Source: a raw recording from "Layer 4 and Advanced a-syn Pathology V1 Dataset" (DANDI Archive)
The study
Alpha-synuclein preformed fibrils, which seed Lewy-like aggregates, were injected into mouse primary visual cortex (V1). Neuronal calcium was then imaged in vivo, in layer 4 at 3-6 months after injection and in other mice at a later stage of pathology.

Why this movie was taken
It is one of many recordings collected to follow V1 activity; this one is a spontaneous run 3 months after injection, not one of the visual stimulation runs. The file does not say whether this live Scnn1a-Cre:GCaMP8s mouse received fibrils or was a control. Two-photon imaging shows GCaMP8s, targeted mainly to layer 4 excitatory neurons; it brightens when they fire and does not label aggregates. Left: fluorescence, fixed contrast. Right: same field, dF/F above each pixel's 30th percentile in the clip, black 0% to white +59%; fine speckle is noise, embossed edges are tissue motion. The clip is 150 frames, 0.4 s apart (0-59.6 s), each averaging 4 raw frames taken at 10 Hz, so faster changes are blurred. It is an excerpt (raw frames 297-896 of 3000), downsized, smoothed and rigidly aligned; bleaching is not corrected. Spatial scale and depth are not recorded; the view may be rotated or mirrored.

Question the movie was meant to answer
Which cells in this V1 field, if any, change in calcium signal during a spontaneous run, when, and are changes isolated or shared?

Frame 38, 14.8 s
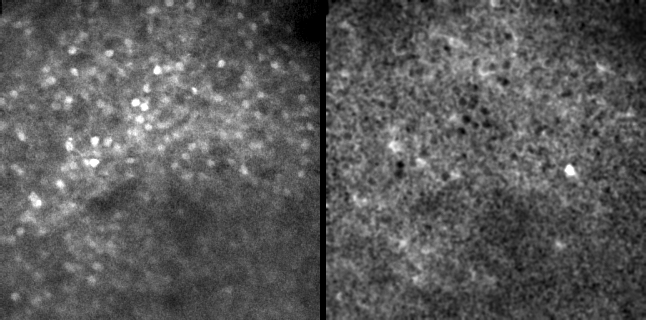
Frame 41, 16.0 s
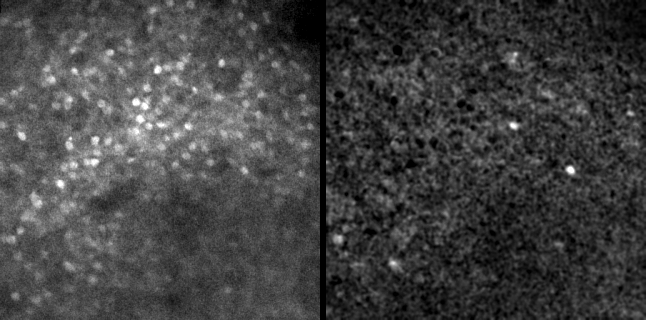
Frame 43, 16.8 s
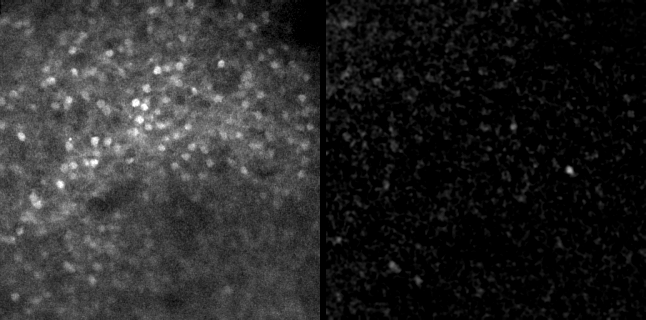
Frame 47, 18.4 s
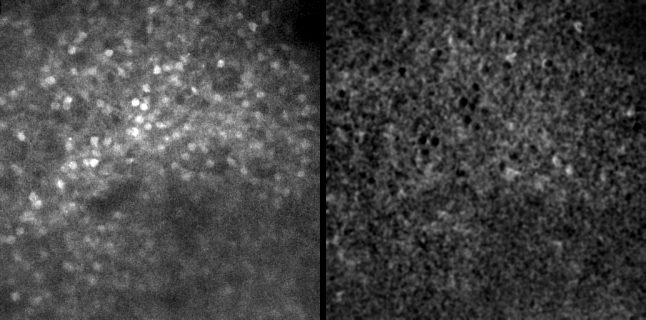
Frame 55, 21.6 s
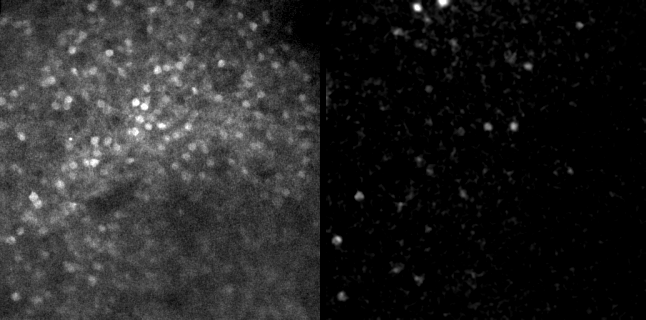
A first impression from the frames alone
The broad rise spares both bright somata and the unlabelled corner, so a simple gain or offset change does not explain it. Frames: at 15.2, 32.8, 35.6, 42.8 and 57.6 s dF/F rises across the neuropil, while the nearly unlabelled corner stays comparatively dark. Many bright somata also fail to rise by the same fraction, most clearly at 14.8-18.4 s. Inference: a laser or detector gain change should lift bright somata by the same fraction, and a light leak or offset should lift the dimmest corner most. Neither pattern is seen. Real calcium in labelled dendrites and axons, or out-of-focus fluorescence moving with tissue, fits better. This strengthens the neural reading without proving it. The way dF/F was computed in very dim pixels could hide a rise in the corner.

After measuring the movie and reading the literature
Shared background flashes; the dark corner brightens too
In 8 of 8 field-wide brightenings measured in this movie, the glow between cells rose by a larger fraction than the bright cell bodies' own light, but the dark corner that looked unaffected actually brightened too, and tissue movement in depth could not be tested.

The decisive test for axial motion could not be run: there is no z-stack, non-calcium channel or running record, and only one bright frame here was as sharp as typical quiet frames. What follows excludes a pure gain or offset change; it does not prove calcium.

Several times in this minute the V1 field brightens for one to a few 0.4-s frames. The first reader argued that bright cell bodies and the dark corner are both spared. One half survives.

The corner half is wrong. Its pixels are mostly clipped at black, and the dF/F panel damps dim pixels. A censored fit shows it rising 13 raw units, where tissue predicts 12; it rises in 5 of 5 testable movies. A uniform leak is still excluded, since it would light 98% of corner pixels against 42% seen, but the corner behaves as gain would predict.

The soma half holds here. Neuropil rises in proportion to baseline, which gain also predicts. The deciding measure is a cell's excess over its surround. Injected gain of 1.22 raises it 1.21-fold; injected smooth neuropil 1.02-1.06. In the movie it rose 1.07 against 1.23 in neuropil, lower in 99 of 107 bright somata and in 8 of 8 events. Raw soma light fell in at most 8 of 215 cells, so the black dots are not silencing.

Results against my reading: soma excess follows neuropil with slope 0.23-0.49 depending on method, so neuropil is not the whole story. Non-zero fitted blur occurs in 4 of 19 event frames and only 1 other. Gain plus strong blur would mimic the data. Event maps differ (20 of 28 pairs |r|<0.3), but 2 of 8 are no more uneven than quiet frames. Across movies the gap is robust in 4 of 6, depends on dark level in one and is absent in one; sharpness matching shrinks it.

Processing: clipping and damping produced the spared-corner appearance. Averaging four frames and rigid alignment can add blur and hide fast motion; the 60-s excerpt limits event number; the estimated dark level alters fractions but not the main movie's count. None of these raises the field mean itself.

I infer shared calcium in dendrites and axons plus out-of-focus light, with axial motion the live rival. The nearest opened paper, PMC5519560, already describes field-wide neuropil and its contamination of somata; PMC6971207 shows separable layer 4 neuropil. No source paper was found. What is left is practical: subtract neuropil, and do not use a clipped corner as a control.

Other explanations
1. Axial motion or state-locked tissue displacement as main cause: 0.25. For: sharpness correlation falls with brightness (r -0.71); non-zero blur concentrates in events; gain plus 1.5 px blur gives 0.97/1.13, near the data. Against: fitted blur 0 in 15 of 19 event frames; steady frames still show the gap. Untestable without a z-stack.

2. Laser/detector gain or absorption (blood volume) change alone: 0.05. For: neuropil and corner fit it. Against: 99 of 107 somata fall short; injected gain is recovered; event maps differ. A mixed contribution is not excluded.

3. Uniform light leak: below 0.02. It would light 98% of corner pixels; 42% seen. Neuropil dF grows from 22 (dim) to 73 (bright) at frames 38-39.

4. Somatic silencing: not supported; raw soma falls in at most 8 of 215.

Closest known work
PMC5519560 (nearest; passages read): V1 layer 2/3, OGB and GCaMP6s. Stimulus-independent neuropil modulation is coherent to at least 200 um and much more correlated than cells; axial light contaminates somata (scale about 0.6, from vessel lumens). Same: shared neuropil, soma contamination, vessel signal. Differs: layer, indicator, no fibrils. Left as new: only this clip's gain/offset test and clipped-corner caution, which are methodological.

PMC6971207 (passages read): Scnn1a-Cre layer 4 of V1; neuropil and somatic calcium change oppositely with familiarity. Differs: evoked, one-photon endoscope.

PMC7318612 (passages read): z-motion creates intensity changes in V1 imaging; supports rival 1. Differs: synaptic boutons.

PMC8643497 (passages read): fibril seeding (striatal) with cortical calcium imaging; corrects for local neuropil. No matching result in passages read.

PMC12119086 (opening seen only, not opened): haemodynamic occlusion in two-photon GFP imaging.

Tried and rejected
Corner as unlabelled control: clipped, damped, and it rises. Neuropil dF against F0 to reject gain: fits gain almost perfectly. Fine-structure slope 0.49, partial slope 0.41 and large-aperture excess 1.105: less extreme than the small-ROI result and kept as evidence against a constant soma signal. Sharpness-matched frames: 1 in main, too few; elsewhere 16238989 1.054 v 1.113, 16238965 1.048 v 1.128, 16238998 1.097 v 1.114, 16239078 1.075 v 1.089, and 16239314 reversed, 1.146 v 1.093. So sharpness matching shrinks the gap. 16239314 corner: too few pixels.

